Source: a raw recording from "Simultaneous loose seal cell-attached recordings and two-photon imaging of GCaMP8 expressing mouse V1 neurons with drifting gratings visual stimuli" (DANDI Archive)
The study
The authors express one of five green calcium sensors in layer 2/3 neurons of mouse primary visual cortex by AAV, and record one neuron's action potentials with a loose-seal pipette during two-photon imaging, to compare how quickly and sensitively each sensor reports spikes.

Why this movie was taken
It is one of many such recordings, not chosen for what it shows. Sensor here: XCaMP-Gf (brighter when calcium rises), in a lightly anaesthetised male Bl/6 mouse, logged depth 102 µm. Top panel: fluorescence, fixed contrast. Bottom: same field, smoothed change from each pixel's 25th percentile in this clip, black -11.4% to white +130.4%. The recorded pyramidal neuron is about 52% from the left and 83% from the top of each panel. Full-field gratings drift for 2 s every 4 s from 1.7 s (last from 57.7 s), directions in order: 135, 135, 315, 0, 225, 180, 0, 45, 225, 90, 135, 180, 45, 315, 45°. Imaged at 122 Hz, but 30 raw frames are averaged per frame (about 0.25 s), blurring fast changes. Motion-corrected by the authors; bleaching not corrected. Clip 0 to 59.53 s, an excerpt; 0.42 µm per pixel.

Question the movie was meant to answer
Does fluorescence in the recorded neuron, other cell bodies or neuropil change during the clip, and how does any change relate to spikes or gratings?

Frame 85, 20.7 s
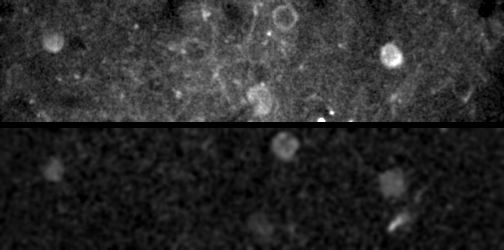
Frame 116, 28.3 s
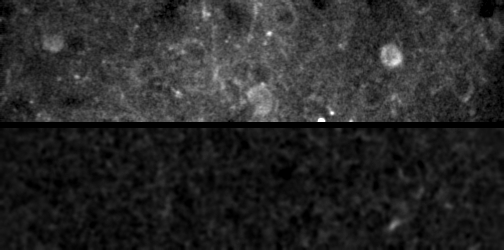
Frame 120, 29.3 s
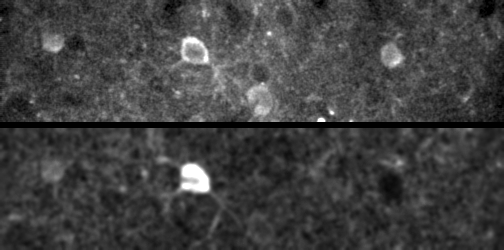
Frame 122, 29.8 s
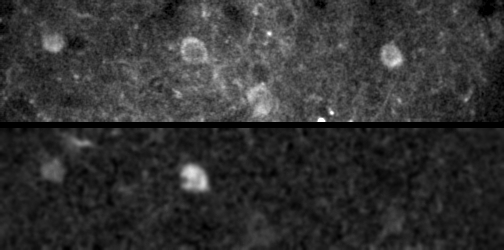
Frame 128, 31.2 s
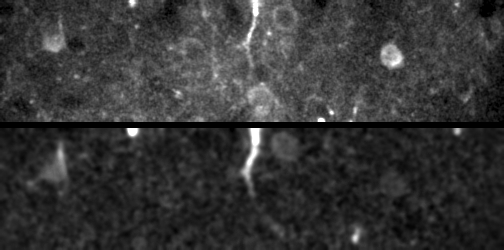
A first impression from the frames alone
A process beside the left filled body loads in all three 45° trials and strongly in the first 225° trial: a candidate grating-tuned dendrite the notes did not tally. Seen in frames and notes: the process loads at 18.0-19.7 s (first 225°), 31.0-31.2 s (first 45°), 46.2 and 47.2 s (second 180°), 50.9 s (second 45°) and 57.8-58.1 s (third 45°). These strong events all fall within gratings. Three are in 45° trials and one is in 225°, which is the same orientation drifting the other way. Inference: it could belong to a neuron preferring the 45/225 axis, making it the most repeatable stimulus link in a clip judged to have weak links. Against this, the second 180° trial also drove it, the second 225° trial gave only a doubtful trace near 35.7 s, a faint trace at 56.1 s lies between gratings, and the 57.8 s event comes very close to onset. Orientation tuning in mouse V1 is established, but the pattern was picked after the fact.

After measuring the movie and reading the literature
Distant neurites flash together, mostly during moving stripes
In one minute of mouse visual cortex, a thin nerve-cell branch flashed in 8 of 15 moving-stripe trials, almost always together with a spot 0.17 mm away that may belong to the same cell, and not only for the stripe angle first suggested.

First, what could not be settled. The tests this claim needs most, tuning over the full session at 122 Hz and a z-stack to see whether the two sites join, could not be run. The shift test on grating timing came out against it (p=0.13 strict), and a search over 52 recurrent sites in four movies would give one grating-only site by chance 24% of the time.

A thin process at the margin of the left filled body does flash, up to z 13.3, with the same line shape each time. It is not part of that body: it lights while the body is at or below baseline, it runs past it, and the traces hardly correlate (r=0.14).

The first reader's tally was selective. The second strongest event (6.15 s) is in a 135° trial, and events at 15.5 s (0°) and 22.4 s (180°) were missed. Four of five 45/225 trials respond, and four of ten others; the best-axis test gives p=0.17. A broad 0-45° preference remains possible (vector p 0.03-0.07 for the process) on one 90° trial and after several analyses. The last event does start after onset (frame 236, not 235).

The grating link is suggestive. Events occur in 8 of 15 gratings and 1 of 15 gaps; 15 of 16 event frames are at least half in a grating, the other mostly after offset; paired p=0.0013. In three other movies 0 of 44 sites behaved so.

The firmest result is one the first reader did not list. A spot about 166 µm away shares the trace: r=0.81, 15 of 16 process event frames, both halves of the clip, beyond shifted and trial-shuffled controls. I infer one neuron (about 75%). Against it: a spot-only event at 18.2 s, weaker ones at 27.06 and 35.18 s, a spot rise just before the 17.7 s onset, and event amplitudes that do not co-vary (r=-0.27).

Averaging 30 raw frames cannot create a line or a remote match, but it blurs onsets and order below 0.25 s and makes frame 81 ambiguous. The one-minute excerpt leaves 15 trials, with 90° once and 270° never. Motion is at most 0.1 px and field-wide brightness does not explain it.

Sibling tuft branches of mouse V1 neurons are known to share transients and orientation preference (PMC6974354). The source paper, in the passages read, analyses cell bodies. This is one new instance of a known kind.

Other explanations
1. Strict 45/225 tuning (first reader): about 12%. For: 4 of 5 trials, all three 45°. Against: 4 of 10 other trials respond, including 135°, 0° and both 180°; the second 225° trial does not reach threshold; best-axis p=0.17.
2. Grating-responsive without orientation preference: about 20%. For: best-axis and F tests on the process not significant. Against: 135/315 and 90 give 1 of 6 trials; spot F test p=0.01.
3. Spontaneous events that happened to fall in gratings: about 20%. For: circular-shift p 0.09-0.13 and family-wise 24%; frame 81 mostly after offset. Against: paired p=0.0013; independent bout placement p=0.0006 uncorrected, with the tail.
4. Two different neurons with shared tuning or shared local input: about 20%. For: spot-only events, no amplitude match. Against: frame-level match beyond trial shuffling.
5. Process belongs to the filled body: about 4%; r=0.14, events with the body dark.
6. Motion, field-wide brightness, stimulus light or scan ghost: under 3%; shift at most 0.1 px, whole-field r=0.22, sites on different rows with different shapes.

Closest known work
PMC6974354 (opened, passages), the nearest: mouse V1 layer 5 apical tufts with drifting gratings. Same: branches of one neuron share calcium transients (r=0.92), visual stimulation raises tuft activity, preferred orientation similar across branches. Differs: awake mice, GCaMP6, neurons reconstructed; here identity is inferred, XCaMP-Gf, light anaesthesia, one minute. What is left as new is only this instance.
PMC6879601 (opened, passages): orientation tuning of layer 2/3 somata survives dendrite ablation; somatic readout.
PMC10060165 (opened, passages): source; somatic tuning in the passages read.
PMC10192216 (not opened; search result): somata and apical dendrites in mouse visual cortex over days.

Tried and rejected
Strict 45/225 tuning. 1 Hz phase locking. Filled-body attribution. Motion and field-wide brightness. My own '16 of 16 frames in gratings' (now 15 of 16). My own 'spot independent confirmation of tuning': same events, so not independent. rec_15971998 as far-pair control. Post hoc 0+45 against 90+135 (p=0.004 process, 0.0006 spot): grouping chosen after seeing the data, not used as evidence.

